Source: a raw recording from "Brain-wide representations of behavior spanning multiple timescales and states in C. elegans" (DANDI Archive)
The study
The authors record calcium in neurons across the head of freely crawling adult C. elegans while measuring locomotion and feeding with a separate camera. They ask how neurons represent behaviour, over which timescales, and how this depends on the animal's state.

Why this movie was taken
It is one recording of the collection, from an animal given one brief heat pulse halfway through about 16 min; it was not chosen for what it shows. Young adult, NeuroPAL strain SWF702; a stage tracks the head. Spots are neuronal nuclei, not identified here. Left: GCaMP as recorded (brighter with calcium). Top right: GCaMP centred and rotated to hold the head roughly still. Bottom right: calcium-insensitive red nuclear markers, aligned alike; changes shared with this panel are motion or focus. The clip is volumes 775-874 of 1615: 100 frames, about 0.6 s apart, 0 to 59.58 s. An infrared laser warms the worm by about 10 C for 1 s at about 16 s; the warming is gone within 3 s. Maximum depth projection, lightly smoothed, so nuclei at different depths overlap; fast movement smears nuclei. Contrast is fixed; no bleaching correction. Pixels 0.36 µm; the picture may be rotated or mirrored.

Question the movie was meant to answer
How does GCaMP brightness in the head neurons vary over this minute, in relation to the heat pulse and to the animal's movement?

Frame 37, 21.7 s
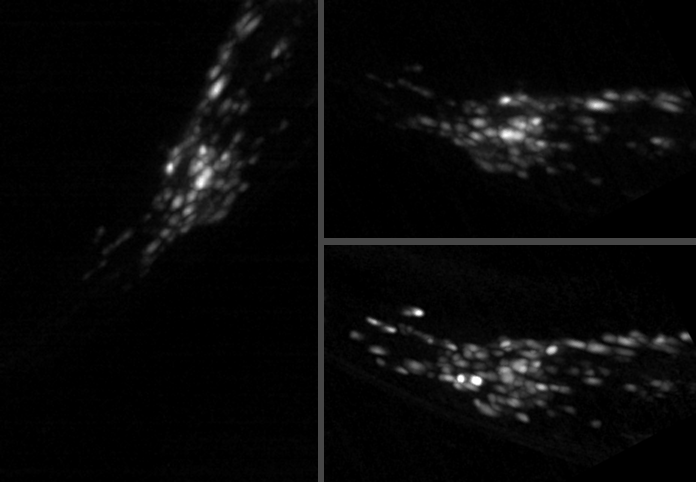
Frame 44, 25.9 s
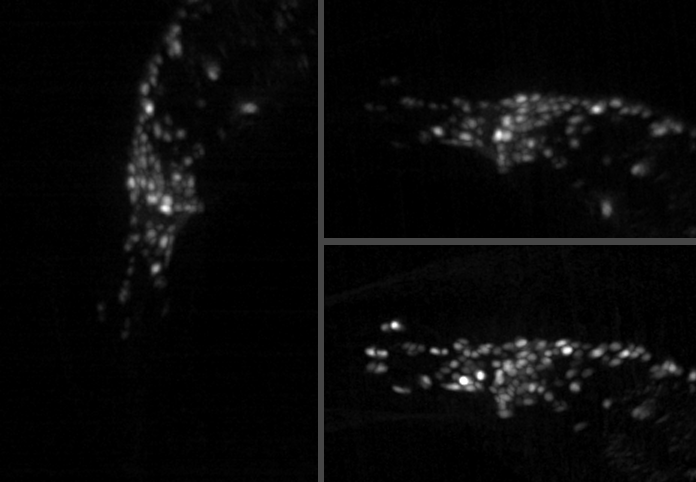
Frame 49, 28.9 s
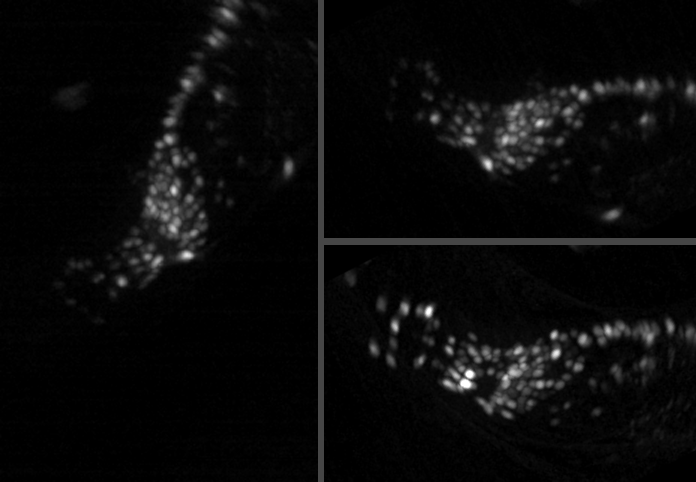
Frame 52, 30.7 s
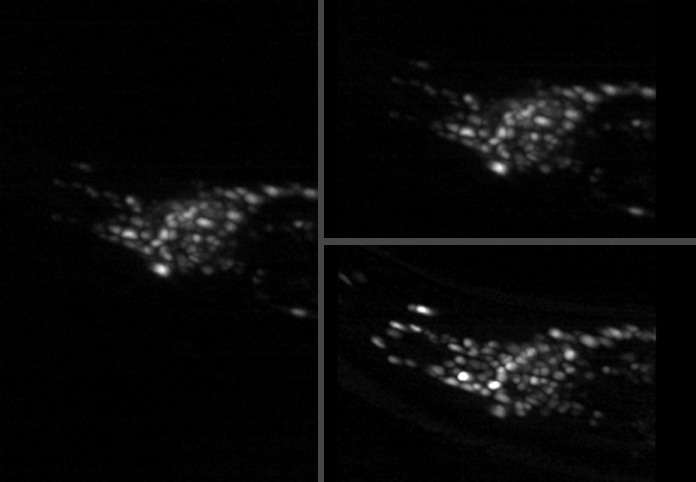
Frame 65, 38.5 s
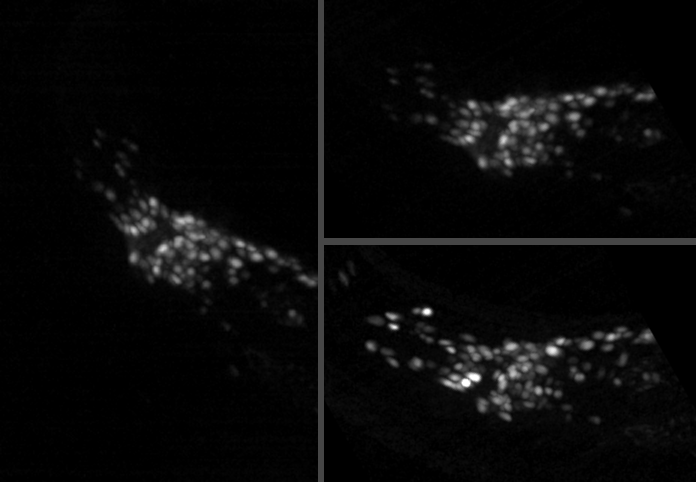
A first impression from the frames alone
A dorsal neuron transiently becomes the brightest cell in the first forward run after heat, then falls before the next reversal. Frames: its GCaMP more than doubles from 26.5 s, peaks near 30 s and halves by 34.9 s without a matching red change; it does not repeat in the slower second forward run. Established: a dorsal ganglion near the ring contains RID, reported to sustain forward movement, and ALA, linked to stress-induced quiescence; RMED is a head motor neuron in the ring region. Inference: RID-like activity, a head-bend signal, or a delayed after-effect of the heat are all open. The decline beginning about 3 s before backing could mean that loss of this activity helps end the run.

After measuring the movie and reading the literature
A dorsal forward-run neuron, probably RID, after heat
One nerve cell on the worm's dorsal side brightened about fourfold as the worm first crawled forward after a heat pulse, and cells in the matching place brightened in most forward runs of three other worms, two of them before any heat in the clip and one never heated, so it looks like the known forward-crawling neuron RID and not a heat response.

What could not be tested comes first: the clip has no identifying colours, no depth and only one minute, so the cell's name, its 3D ratio and its dependence on heat over the whole recording are untested.

The worm was warmed at about 16 s, backed up until 22.9 s and crawled forward. One dorsal nucleus just behind the nerve-ring gap then brightened from about 130-260 to about 1000 raw units at 30.1 s and fell to 445 by 34.9 s, with red steady near 440-610. Two cluster neighbours show little of it; a third rises partly. It was the brightest head nucleus only at 28.9 and 30.1 s. Position chosen from either half of the clip held in the other. Depth projection could overlap cells and clip the peak, but is unlikely to make a fourfold ratio change with red flat.

The second forward run is mixed: the signal climbs to 530-550 and then drains in the long reversal, but its last 3 s are only 1.06 times the preceding brief reversal. The fall after 30 s accompanies slowing, so the idea that losing this activity ends the run is not supported, and no perturbation tests it.

Other worms point to forward crawling and not heat. In rec_16049384 the matching nucleus rises in 3 of 3 forward runs, one before heat (199 to 744). In rec_16049371 it rises in 3 of 3, modestly, most before heat (194 to 401), though red rises too and another nearby nucleus is more forward-high. In the unheated worm rec_16049365 the dorsal region at least doubles relative to red in 3 of 5 runs. Altogether, fixed nuclei in three worms rose in 7 of 8 forward runs. Against this, rec_16049380 and rec_16049375 gave no secure cell, and one held-out half in each went the wrong way.

This matches the published behaviour of RID, a peptide-releasing neuron in the anterior dorsal ganglion: low in reversals, peaking about 10 s after speed rises, falling after backing starts (PMC5120884). The metadata put the target on the dorsal side. RID remains an inference, about 0.65; a forward-active dorsal neuron is about 0.8.

Rivals: a head-bend signal correlates weakly in forward frames (rho 0.43) but not across the transient (rho -0.12). A heat after-effect cannot explain runs before heat or in an unheated worm, though in the main worm the only clear rise did follow heat. 

The Cell paper could not be opened, so whether it plots this is unknown. Nothing here is established as new: it is a fair sighting of a known cell type's known behaviour, which the archive's labelled traces could settle.

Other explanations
1. Delayed heat after-effect, including ALA: about 0.08 as main cause. For: in the main worm the only clear rise (1 event) follows heat, and it has no true forward run before heat; the second forward run adds almost nothing over the reversal before it. Against: 2 of 2 forward runs before heat in rec_16049384 and rec_16049371, and 3 of 5 runs in an unheated worm. Heat-raised gain is not excluded in the main worm.
2. Head-bend signal (RMED or similar): about 0.12. For: in forward frames a crude curvature proxy correlates (rho 0.43, p 0.009; all frames 0.24, p 0.017). Against: rho -0.12 (p 0.58) across the transient, -0.07 in reversals; rise and fall over about 10 s; plateau of about 20 s in rec_16049384. RMED oscillates with SMDD in PMC7014571.
3. Another forward-active dorsal neuron, or different cells in different worms: about 0.12. Homology rests on position only; weakest in rec_16049371.
4. Focus, roll, overlap: about 0.03 in the main transient (red flat, ratio fourfold). More serious for the small rises in rec_16049371 and rec_16049365.
5. Loss of this activity ends the run: not supported. In the main movie the fall goes with slowing (1 event); around 40.9 s in rec_16049384 most of it follows reversal onset (786 -> 579 -> 255); it stays raised through the brief 34.3-36.7 s reversal. No perturbation, so causation is untested.

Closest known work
Nearest, opened: PMC5120884 (Lim et al. 2016). RID calcium is low in reversals, rises in forward movement with about 10 s lag to peak, and falls after the change to reversal; soma in the anterior dorsal ganglion; ablation makes forward movement less sustained. Same: position, sign, slow rise, decay. Differs: RID labelled genetically, no heat, 10 animals. Left as new: nothing established; only the sighting of an RID-like cell in the first run after a heat pulse, in one worm.
Opened: PMC7014571, RMED and SMDD oscillate together, a rival identity. PMC13277833, same lab, cites RID-dependent speeding after aversive cross-modal stimuli and the stable response to one heat stimulus (with ADA); no RID heat response in the passages read. PMC9882198, mod-1 rescue in RID or ALA gives transient slowing.
Abstracts only: PMC5142811, PMC6162336, PMC8439659.

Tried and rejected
- First tracker slipped on some frames; replaced by a multi-template one. Failures remain (for example frames 3, 41, 52, 53, 86).
- Picking the forward-minus-reversal maximum is circular. Repeated with held-out halves: main passes 2 of 2 (569/231, 376/187), rec_16049384 2 of 2, rec_16049365 2 of 2 but with red changing. rec_16049371: 305/232 at the target; the other half chose a different place. rec_16049380: 462/556 and 476/212 at a different place. rec_16049375: 524/364 and 270/341.
- Circular-shift null passed in 3 of 3 fixed nuclei, but traces are slow and autocorrelated, with few runs.
- The first unheated-worm trace was from a chosen maximum; the run table uses a regional maximum, so it is not proven to be one nucleus.
- Velocity correlations use 20 bins and mixed lags (main 0.34 at lag 0, 0.55 at one bin; rec_16049375 0.26, 0.15, -0.19): supportive only.
- My first draft called the second run a repeat; the run-by-run test (1.06x) does not support that.
- A bright dorsal object further back (frames 43-57) was not analysed.
- Projection and excerpt: the maximum projection can overlap nuclei at different depths, smearing lowers peaks, display clips at 1070, and the one-minute excerpt leaves out other forward runs of this worm.

